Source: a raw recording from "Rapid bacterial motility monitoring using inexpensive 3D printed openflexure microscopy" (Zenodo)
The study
The authors test a miniature soft-agar motility assay for antibiotic susceptibility. Diluted overnight cultures of Pseudomonas aeruginosa or Escherichia coli were added to the open end of 200 µm microcapillaries of 0.4% Mueller-Hinton agar with gentamicin, ceftazidime or no antibiotic, and filmed on a low-cost microscope.

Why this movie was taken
It is the E. coli ATCC 25922, gentamicin 4 µg/mL recording, one inlet per condition; there is no untreated E. coli recording. Cells (about 1e8 CFU/mL) are unstained; time since addition and temperature are unknown. The capillary runs from lower left to upper right, its inlet probably at or beyond the right edge. Top: bright field in grey. Bottom: the same field minus its median over time, band-pass filtered and amplified; moving cells appear as dark or bright dots depending on focus, stationary things vanish, and wall or debris outlines and field-wide grain changes come from drift or compression. The focal plane is thinner than the capillary. About 0.6-0.7 µm/pixel (inferred). Excerpt of 120 frames, each the mean of 2 camera frames, about 0.133 s apart (timing approximate), 41.7 to 57.7 s into the file; no stimulus during it.

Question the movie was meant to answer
Do E. coli move in agar containing this gentamicin concentration, and if so where and how?

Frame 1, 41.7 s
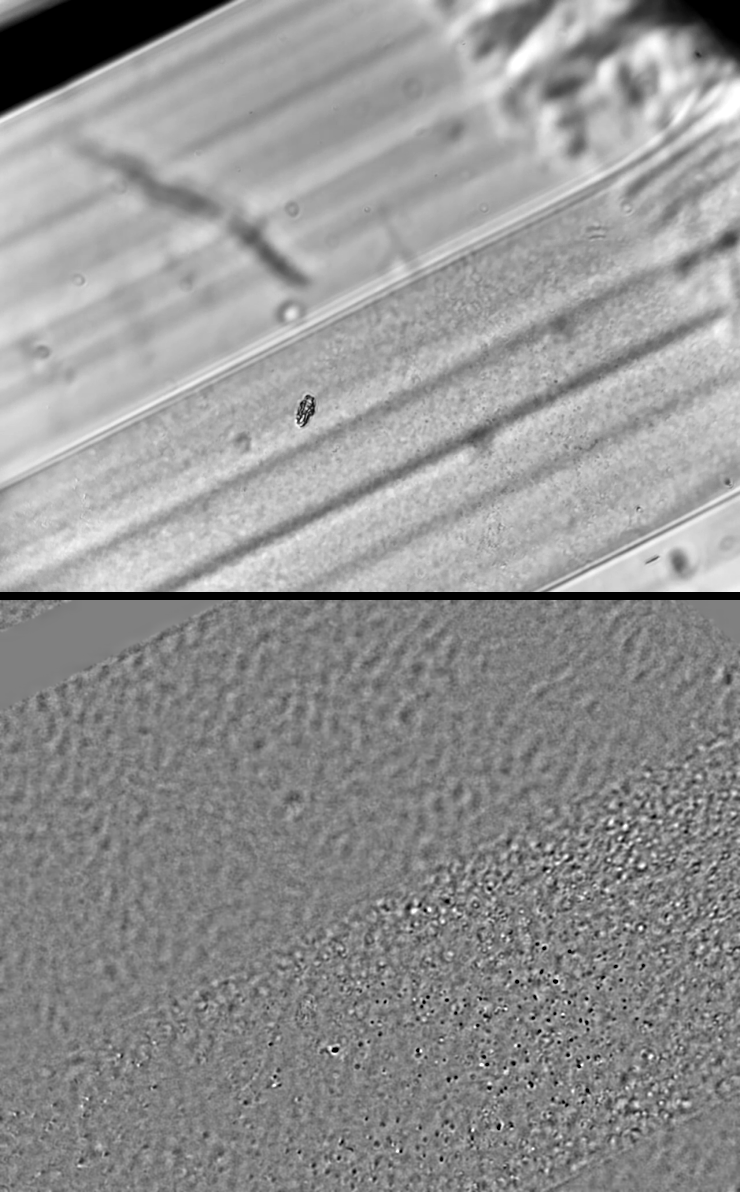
The system is a population of E. coli entering soft agar through the open end of a capillary. Each cell is normally driven by several flagella, whose rotary motors run on the proton motive force. In soft agar, cells generally thread through water-filled pores by running, and tumble to escape dead ends. Gentamicin enters using the membrane potential, binds the 30S ribosomal subunit and causes mistranslation, which in time damages the membrane (PMC8739286). It does not block the motor directly, so flagella already built can keep turning until energy fails. The dose, 4 µg/mL, is above the usual MIC for this susceptible reference strain (about 0.25-1 µg/mL), so the movie asks whether exposed cells still move, and where.

Many cells already occupy the lumen. Compact dots, each probably one cell near focus, and blurred ones at other depths are crowded toward the presumed inlet and sparser deeper in, as expected if cells spread or were carried from that end. The plastic beyond the lumen wall lacks them. Because the median subtraction removes stationary objects, the cells on view have probably changed position during the recording, but one frame cannot separate swimming from Brownian jiggling, flow or drift. Without an untreated recording, any slowing by gentamicin cannot be measured here.

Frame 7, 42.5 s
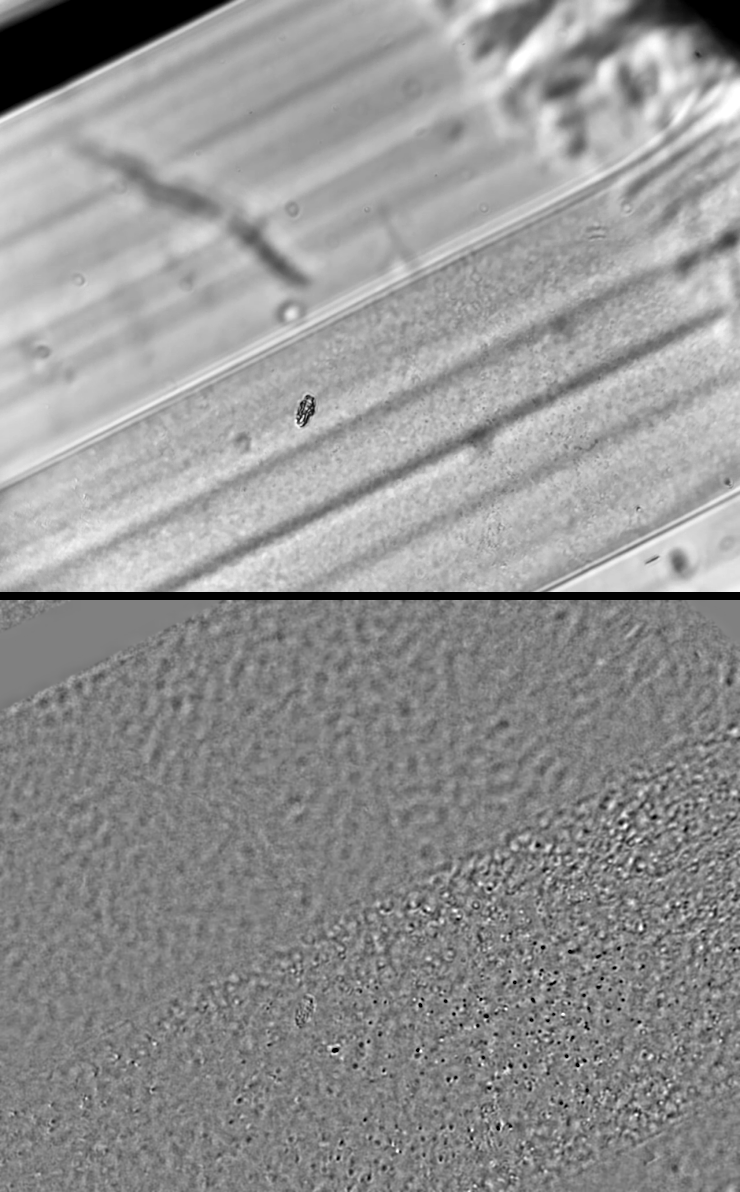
The cells do not run freely through the agar, but they are not simply holding position either: together they creep deeper into the capillary. Of about 200 compact cells that can be followed over these 0.8 s, three quarters shift away from the presumed inlet, typically by only 0.3 µm. About ten move 3-4.5 µm, all of them inward. Blurred cells along the side wall lean the same way. The debris stays within about 0.2 µm, so the view itself is not sliding.

E. coli in liquid typically runs at about 20 µm/s, so an unobstructed run would have carried a cell roughly 15 µm, and I see no track like that. Brownian motion alone would move a cell about 1 µm in this time, which covers the shifts of most cells but not their shared direction. A slow liquid flow into the gel, or along its surface, would give a common direction at unequal speeds. Weak swimming biased inward is the alternative, and 0.8 s is too short to choose. Since truly fixed cells vanish in the subtraction, the cells on view are biased toward movers.

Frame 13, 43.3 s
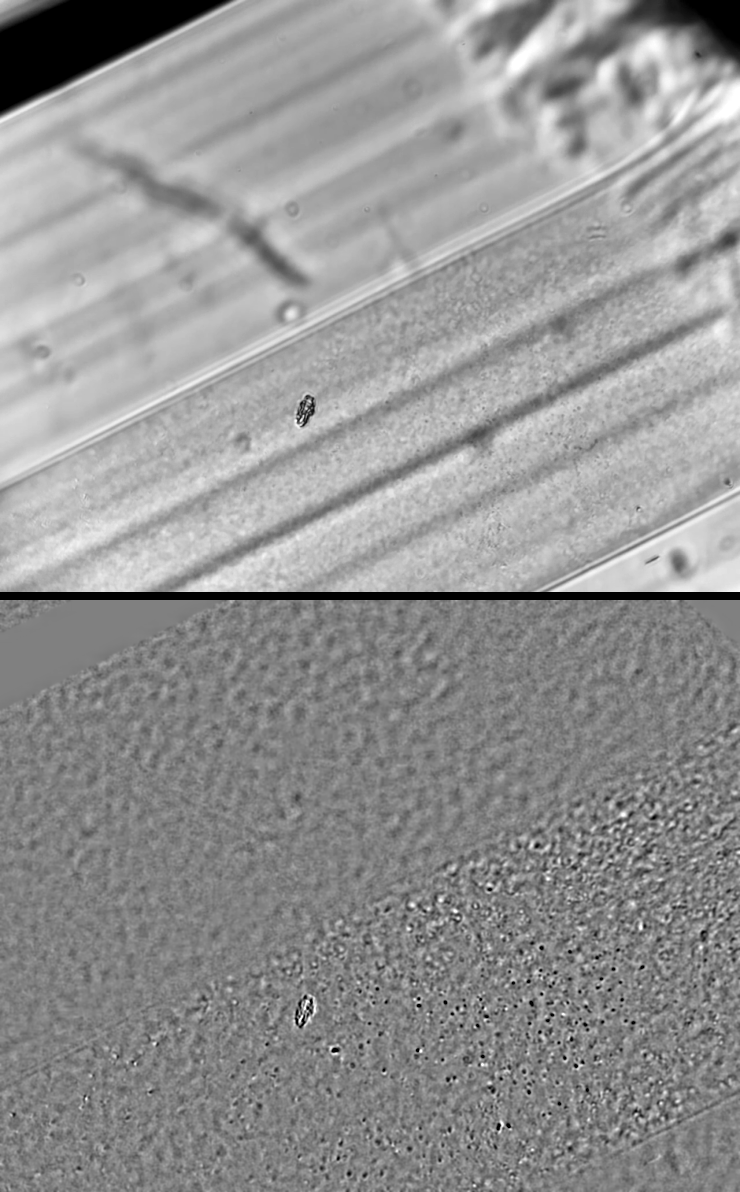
A shared displacement along the capillary is now clear, although free running is still absent. Of about 140 cells followed for the whole 1.6 s, more than four fifths lie farther from the presumed inlet than they started, typically by about 1 µm. Several in the crowded mid-lumen patch have moved 6-7 µm inward at about 4 µm/s, while the conspicuous cell beside the debris has shifted by less than 1 µm. The debris and wall stay put to within a fraction of a micrometre, so stage drift does not explain this.

Such a pattern fits slow liquid flow carrying cells inward, faster in some paths than in others. A gel sliding as one block would move neighbours equally. Flagellar hopping is a weaker fit: in other porous media, E. coli stays caught in pores for a time between short moves, and its hops point in random directions (PMC6502825), whereas here the larger moves all point inward. Gentamicin's contribution remains unknown, because a passively carried cell would move this way with its motors on or off.

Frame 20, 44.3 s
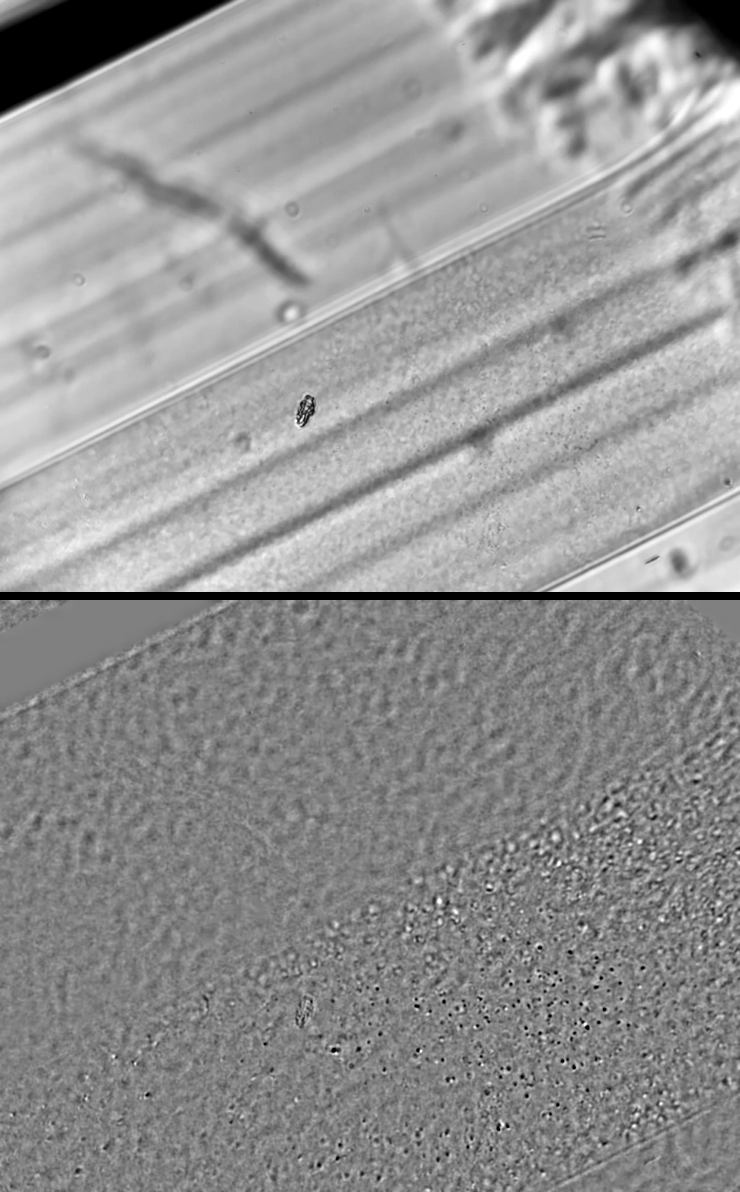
The inward drift separates into faster and slower paths. Three cells that started on the inlet side of the crowded mid-lumen patch have each moved 11-12 µm deeper in 2.6 s, nearly one behind another, at about 4-5 µm/s. Most cells move far less: over the last second the typical inward shift is about 0.4 µm, and the conspicuous cell beside the debris has moved only about 1 µm since the start. Blurred wall cells also shift inward, by somewhat under 1 µm.

The moving cells advance smoothly, without the stops and sharp turns expected of pore-to-pore hopping, so they are probably carried by liquid along a wider passage, such as a fissure in the gel or a gap at its surface. Slow neighbours may lie in tighter gel, at another depth, or in slower fluid.

The agar could still hold back active swimming: E. coli swim plates are usually about 0.2-0.35% agar, and at 0.4% the pores restrict even healthy cells. The absence of free runs is therefore not evidence that gentamicin has stopped the motors.

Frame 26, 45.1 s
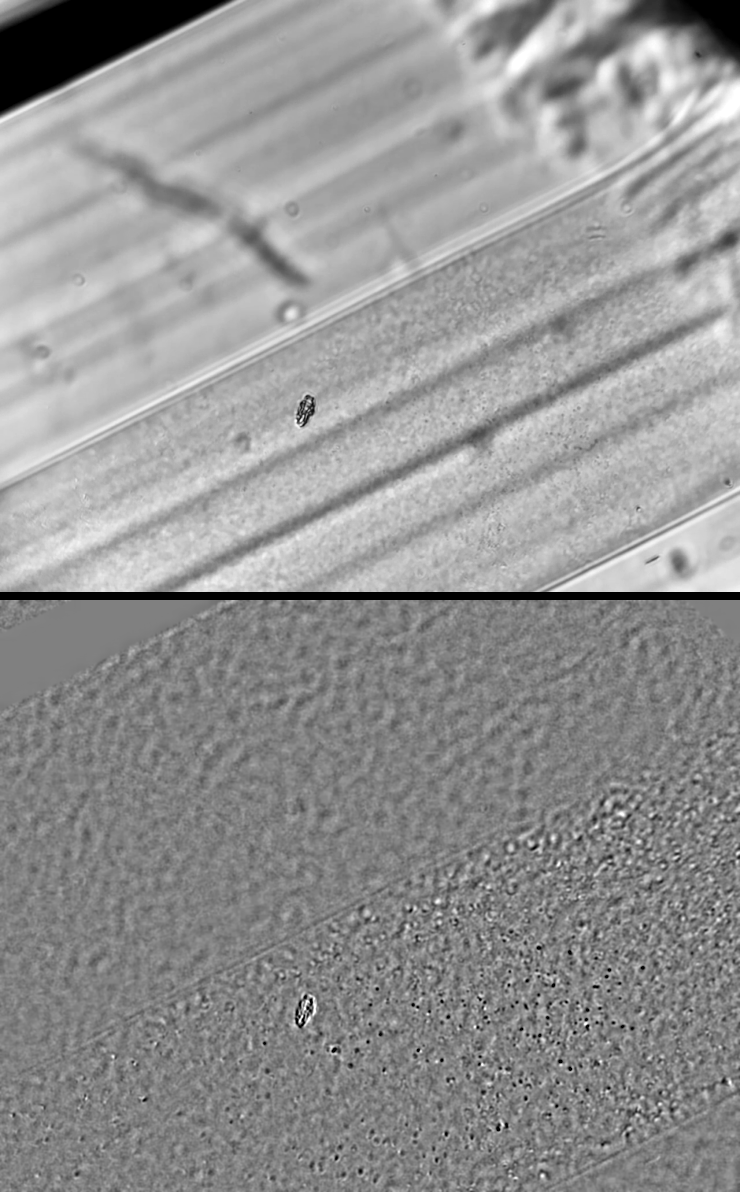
Cells now follow one another along the same route, which argues for flow more strongly than speed does. A cell at the inlet side of the crowded patch passes, at about 4 µm/s, the point another passed roughly a second earlier at similar speed. Of the cells followed since the start, nearly nine in ten have moved inward, and fourteen have gone more than 10 µm in 3.4 s. Free diffusion would move a cell only about 2 µm in that time, and in no preferred direction.

The conspicuous cell beside the debris has stayed within about a micrometre throughout, so the current does not reach every cell equally. Agar pores, contact with a surface, or a sheltered depth could each hold such a cell.

Many cells lose contrast together as the debris outline strengthens, which points to slight drift or focus change; the fading is therefore weak evidence for movement through the focal plane. Their measured displacement is much stronger evidence that cells relocate, but it is displacement by something outside the cell as far as this movie shows, and whether flagella contribute is unresolved.

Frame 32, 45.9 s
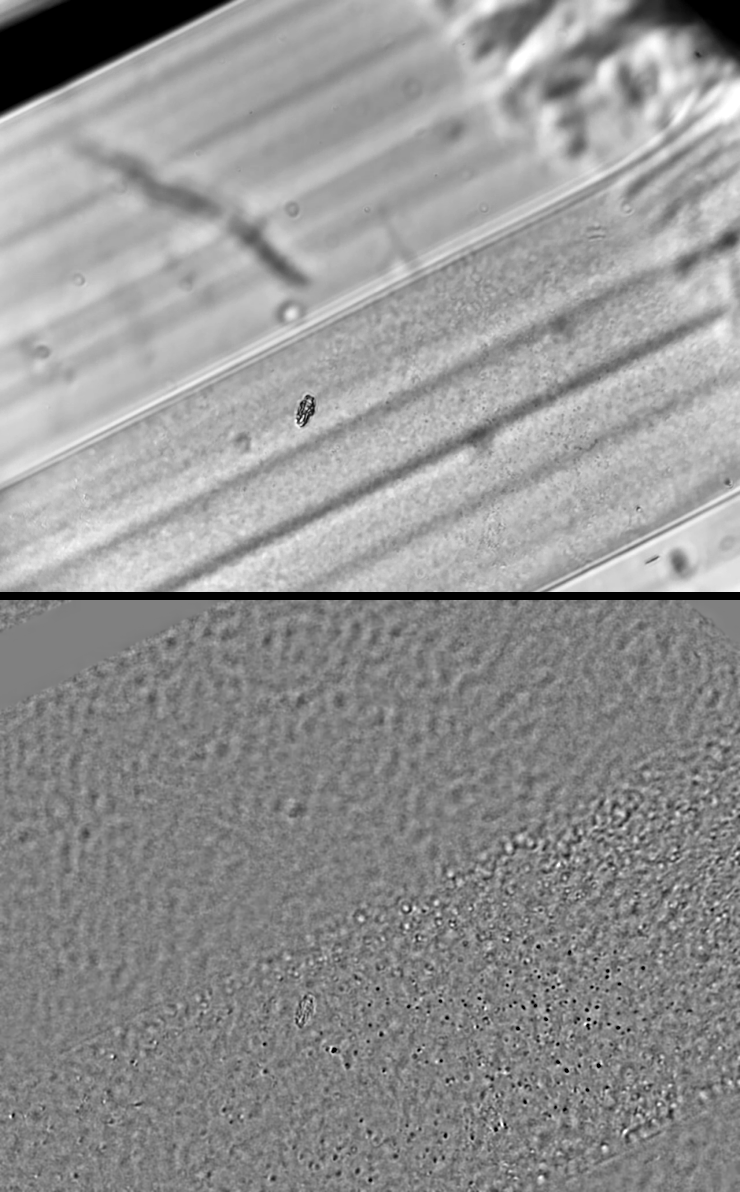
The population splits into cells being carried and cells being held. One cell from the inlet side of the crowded patch has now travelled about 18 µm inward in 4.2 s, while the conspicuous cell beside the debris has moved less than a micrometre in the same time. Many lie in between: those followed since the start have typically moved about 4 µm, nine in ten of them inward. This sample favours movers, because cells that stay still cancel in the subtraction.

In liquid, healthy E. coli typically run for about 1 s and tumble for only 0.1-0.2 s, so 4 s would span several run-tumble cycles and should turn a swimmer's path about. The carried cells instead keep one general heading and differ mainly in speed, as particles in an uneven current would. The held cell fits trapping in a pore or loose attachment, with or without working motors.

As drift eases, the debris outline nearly disappears again while the compact cells remain distinct, supporting relocation. Flagellar hopping remains unproven, as does any effect of gentamicin on it.

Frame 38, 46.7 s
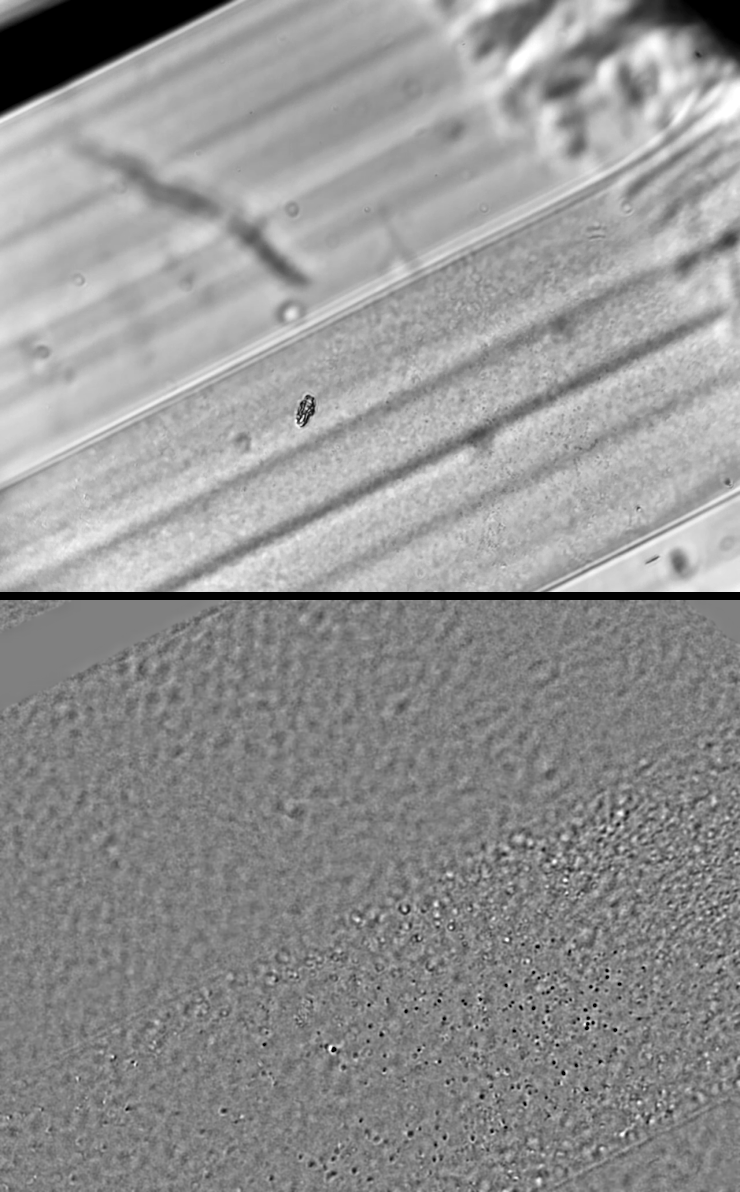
The inward creep continues, with its fastest lanes calmer for the moment. Over these 0.8 s cells typically shift about 0.6 µm away from the presumed inlet and none that I can follow exceeds 3 µm, where earlier intervals had several reaching 4-6 µm. Flow through a gel could ease briefly as passages deform or clog, but few cells set this maximum, so it may be chance. The leading cell has now gone about 20 µm in 5 s. Free diffusion would typically carry a cell 2-3 µm, so this relocation needs either liquid flow or propulsion.

The more conspicuous cell beside the debris has held within about a micrometre for 5 s. Cell contrast weakens widely here. A slow cell close to its usual place partly cancels in the subtraction, so the fading is not a sign that cells stop, leave or die.

Flow needs no working flagella. Trapping and weakened motors could coexist with it unseen, and being carried passively would not show that the cells are dead.

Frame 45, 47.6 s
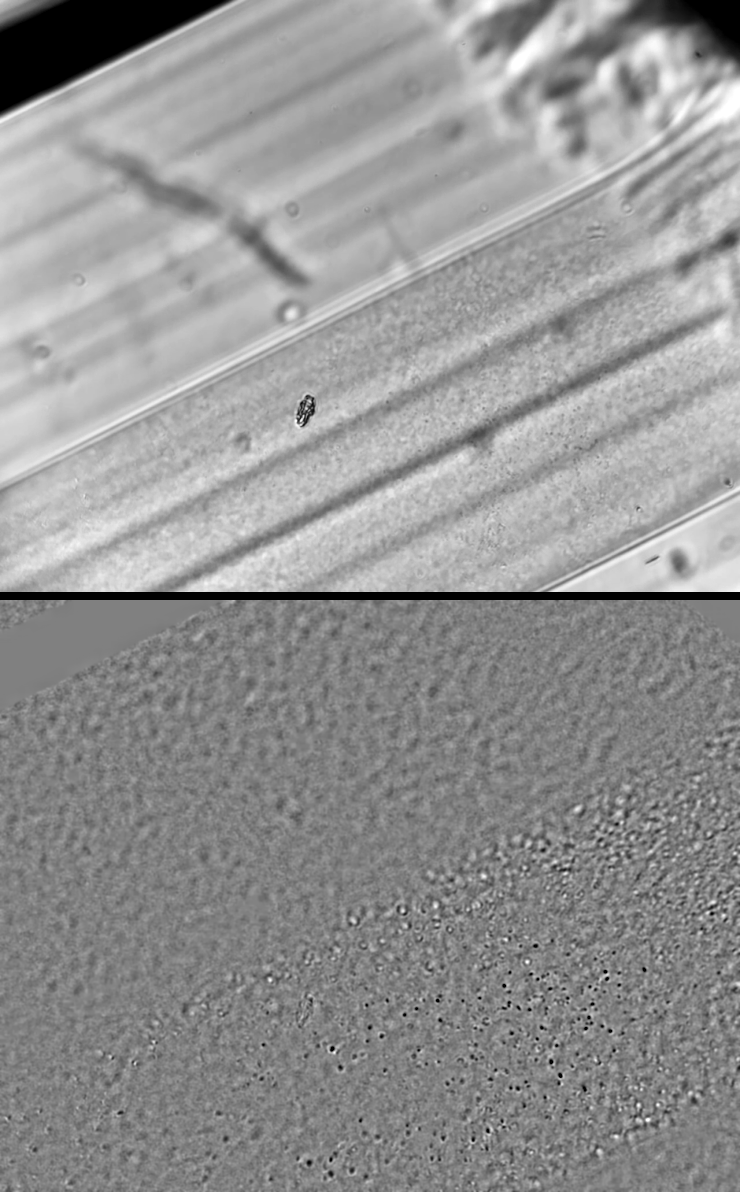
Many cells taken together show transport rather than rest. Of about 120 compact cells followed through this interval, 86% move inward, typically by 0.9 µm in 0.9 s, and about 80% of the blurred cells near the side wall do so too, by a similar amount. The drift therefore reaches both the mid-lumen and the wall. The leading cell has gone about 23 µm in 6 s, and even the conspicuous cell beside the debris has now slipped about 2 µm from its starting place.

I can follow no abrupt departure to a new direction. Flagellar hops of several micrometres are therefore probably rare, short or out of focus, and the larger moves are better explained by the common current.

One blurred spot near the wall turns from bright to dark at nearly the same place. That cell may have shifted in depth, but the debris outline is faintly returning, so slight drift or focus change could do the same, and I do not count it as swimming. Tight pores or weakened motors could each make hops rare, and this movie cannot say which.

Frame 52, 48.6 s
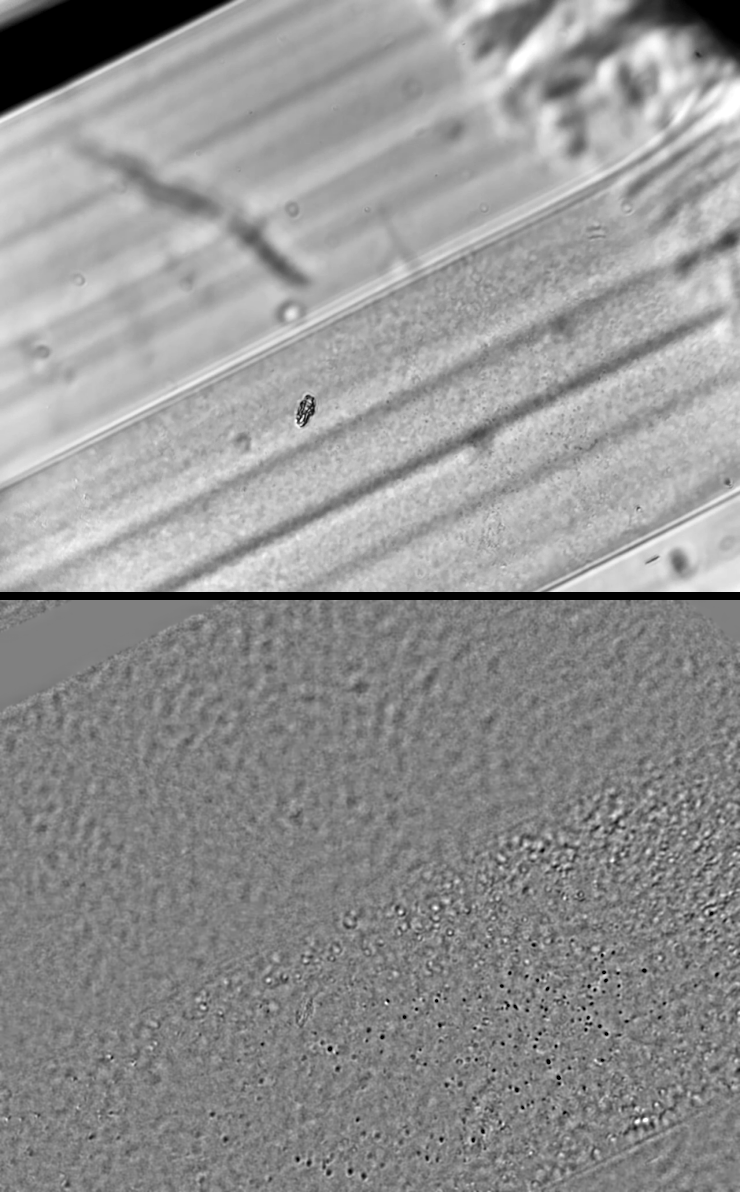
The cells of the crowded patch slide past one another as they are carried inward. Among about 40 followed there, the typical shift in 0.9 s is just over 1 µm, but the range runs from almost nothing to about 3 µm, so neighbours change spacing. Whole-field drift would shift them together. Unequal speeds with one shared direction instead fit liquid moving through paths of different width, or cells at different depths in one current. Brownian jostling adds to this, and none of it establishes flagellar motion.

The conspicuous cell beside the debris is no longer holding its place. It has moved about 3 µm deeper over 7 s, most of that in the last two seconds, so its earlier restraint is loosening. Free diffusion could carry a cell that far, but the direction matches the drift of the others. It may have slipped from a pore or a surface contact into faster fluid.

Agar pores that differ in size or connection could give such unequal freedom. Differences in motor activity need not be invoked, and gentamicin's part remains unknown.

